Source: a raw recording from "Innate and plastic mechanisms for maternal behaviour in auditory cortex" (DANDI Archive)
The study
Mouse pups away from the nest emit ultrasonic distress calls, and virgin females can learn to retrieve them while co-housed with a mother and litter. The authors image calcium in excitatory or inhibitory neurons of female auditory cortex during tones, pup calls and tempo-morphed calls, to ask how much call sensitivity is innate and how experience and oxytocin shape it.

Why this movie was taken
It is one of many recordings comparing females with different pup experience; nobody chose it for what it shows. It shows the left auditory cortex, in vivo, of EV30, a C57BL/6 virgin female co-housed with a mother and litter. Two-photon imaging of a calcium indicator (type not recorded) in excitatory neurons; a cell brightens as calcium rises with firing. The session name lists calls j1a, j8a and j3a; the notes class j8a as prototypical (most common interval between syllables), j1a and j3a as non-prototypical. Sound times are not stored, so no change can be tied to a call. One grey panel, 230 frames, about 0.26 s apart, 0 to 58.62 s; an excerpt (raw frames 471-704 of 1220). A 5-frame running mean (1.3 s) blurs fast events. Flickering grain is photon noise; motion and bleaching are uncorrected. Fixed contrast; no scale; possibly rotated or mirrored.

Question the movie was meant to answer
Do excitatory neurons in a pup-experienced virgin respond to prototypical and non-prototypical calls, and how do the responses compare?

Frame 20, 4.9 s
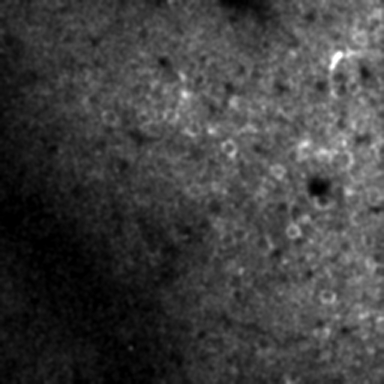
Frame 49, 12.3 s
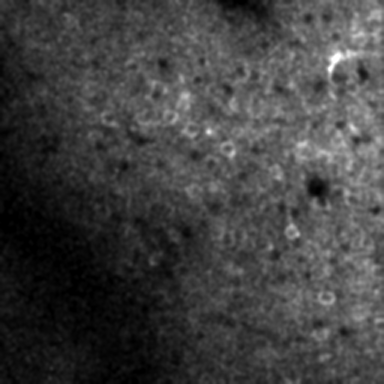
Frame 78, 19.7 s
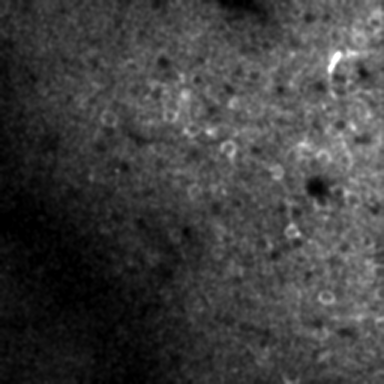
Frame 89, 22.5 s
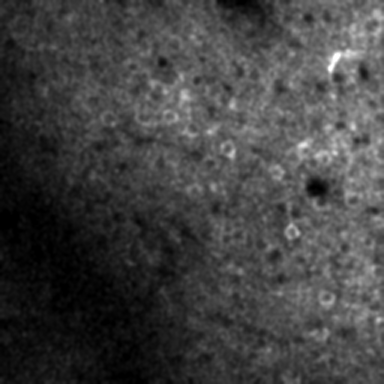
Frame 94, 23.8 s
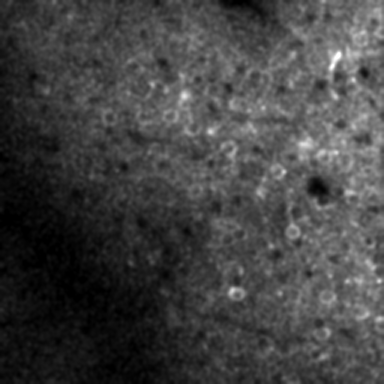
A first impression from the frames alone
The neuropil waves recur about every 40 frames, which looks like a trial clock rather than a loose slow rhythm. The measured wave peaks at 3.1, 13.3, 23.3, 33.5, 44.0 and 54.0 s fall near frames 13, 53, 92, 132, 173 and 212, so the intervals are 39 to 41 frames. Each wave rises and falls within about 2.5 s and leaves the rest of the cycle mostly low, unlike a smooth vasomotion-like oscillation. As arithmetic only, the 1220 raw frames equal 30 blocks of 40 plus 20, which would fit three calls given ten times each after a short baseline. That layout is a guess. A fixed trial period would let responses be partly recovered although sound times are not stored. Sound-evoked input, a movement or arousal reaction to sound, and a vascular rhythm all remain possible.

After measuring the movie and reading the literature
Brain tissue brightens on a ten-second clock
In one 59-second clip from a mouse's hearing cortex, the tissue between cells brightened six times out of six about every 40 frames (10.2 seconds), just after frame numbers divisible by 40, probably because a pup call was played each time, although the sound times themselves are not stored.

What could not be tested comes first: there is no sound log, no sound-free recording and no full-length trace, so the cause of the rhythm is inferred. Two of five other movies show no rhythm and one is weak.

In the main clip the pattern is clear. The neuropil brightens six times out of six, 39.96±0.09 frames apart, and each wave is predicted from the other five to within 0.75 frame. A scan of periods peaks at 40.0, and no phase-shuffled top-left trace among 200 does as well. The running mean widens the waves but cannot make them: smoothed white noise explains at most 0.39 of variance against 0.65 top-left and 0.55 whole field.

The waves are uneven. They are strongest upper left and inconsistent lower right, and are neither a uniform offset nor a uniform gain change. They are mainly neuropil; few cell bodies exceed their surroundings. The first reader's picture of a quiet interval is only partly right: smaller rises occur between waves, with other spatial patterns.

The useful test was absolute timing. Half-rise falls at raw frame numbers divisible by 40, give or take two, which predicts other recordings. In 531, the same field, four of five cycles show the same map at that moment (p=0.010), though its best phase is 2 rather than 0. In 584, another mouse, the phase holds in 6 of 28 regions (p=0.008 corrected over regions). 535 gives a small match (projection 0.19) and fails the regional test; 623 and 1151 fail. Pooled over the five, the upper-left area and small blocks pass (p=0.006, 0.016), but the whole field (p=0.13) and the larger regions (p=0.13) do not. Recording lengths of 620, 1220 and 2020 frames all equal 40n+20.

I conclude that the main clip carries a 40-frame clock tied to the recording index, and that a sound at each tick is likely. Whether the tissue responds to the sound directly or to a small movement or arousal is open: in 531 the whole-field signal follows image shift, and sound-evoked movement explains sound responses in visual cortex.

The biology is mostly expected. The nearest paper I opened repeats ultrasonic syllables at fixed intervals in auditory cortex but subtracts neuropil; neuropil is known to affect sound tuning there. The source paper could not be read. What remains is practical: in this recording, and probably 531, missing event times may be recoverable to within a few frames, but not which call was played.

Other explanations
1. Sound-triggered movement or arousal (about 27%). For: broad signal; small sound-evoked movements explain sound responses in V1 (PMC9905016); in 531 the whole-field trace follows image shift (r 0.75, -0.63). Against: main-movie shift and speed do not follow the clock (eta 0.03-0.16); the pattern in 531 survives motion regression (r 0.68). Axial motion, whisking and pupil are untested.
2. Acquisition or trigger artefact every 40 frames (about 7%). Against: the raw-unit rise varies fivefold between blocks (10-90%: 7.5-38.8) so it is not a uniform offset, and dF/F falls with brightness (r=-0.37), so it is not a uniform gain change; no locked shift. A graded light leak is not fully excluded.
3. Vasomotion or another body rhythm near 0.1 Hz (about 4%). Against: integer period, no drift in six cycles, pulse shape, same absolute phase in 531 and part of 584. Full-length drift is untested.
4. Chance or smoothing (under 1% in the main clip). For the other movies chance is less remote: five tested, two pass.

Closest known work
NEAREST OPENED: PMC11538960 (passages). Same: two-photon imaging in left mouse auditory cortex, ultrasonic syllables repeated ten times at a fixed 5 s interval, and a responsiveness test credited to Schiavo 2020. Different: young mice, cells with neuropil subtracted at 70%, known sound times. Left as new: only a clock recovered from the neuropil of a recording without stored sound times, and its uneven map in this field.
PMC9905016 (passages): sound-evoked V1 activity explained by body movement. Same: broad sound-locked signal. Different: V1, electrodes, movement filmed.
PMC7269667 (passages): neuropil contaminates and adds tonotopic order to cell tuning in auditory cortex. Different: tones.
PMC6901683 (passage): notes nearby processes may be tone tuned.
PMC13321355 (passages): cites time-locked pup-call activity in left A1 of experienced virgins.
PMC8387235 (passages): pup-call responses in left auditory cortex of co-housed virgins, by electrodes and fibre photometry, not two-photon imaging.
PMC11023696 (abstract only): vasomotion locking to a visual stimulus.
PMC6795264 and PMC6618552 were not available.

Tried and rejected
Whole-field 40-frame locking in 535, 584, 623 and 1151: absent. Principal components at 40 frames: no lock in the leading component outside 532 and 531, and in 531 the leading one loses it after motion regression (p=0.041 to 0.33); a fourth component in 584 passes only uncorrected (p=0.025). Somata in 531 and 584: phase 0 ranks fifth of 40 in each. Somatic responses beyond neuropil in 532: weak (4%). In-plane motion as cause in 532: rejected. Uniform light or gain change: rejected.
The upper-left area was chosen from the main movie, so it is arbitrary in other mice; I therefore corrected over all 28 regions, and 584 still passes (p=0.008) while 535, 623 and 1151 do not.
The reader's layout with sound at the start of each 40-frame block after a 20-frame baseline predicts phase 20; half-rise is at 0-2. Either sounds fall at raw frames 40, 80, ... 1200, or each falls mid-trial.
PROCESSING: the 5-frame mean widens waves and blurs onset by about 2 frames but does not create the period. Excerpting limits this to six cycles; absolute phase relies on the caption's raw-frame numbers, uncertain by about 1 frame. Call order cannot be judged from six cycles. First motion script failed and was rerun.

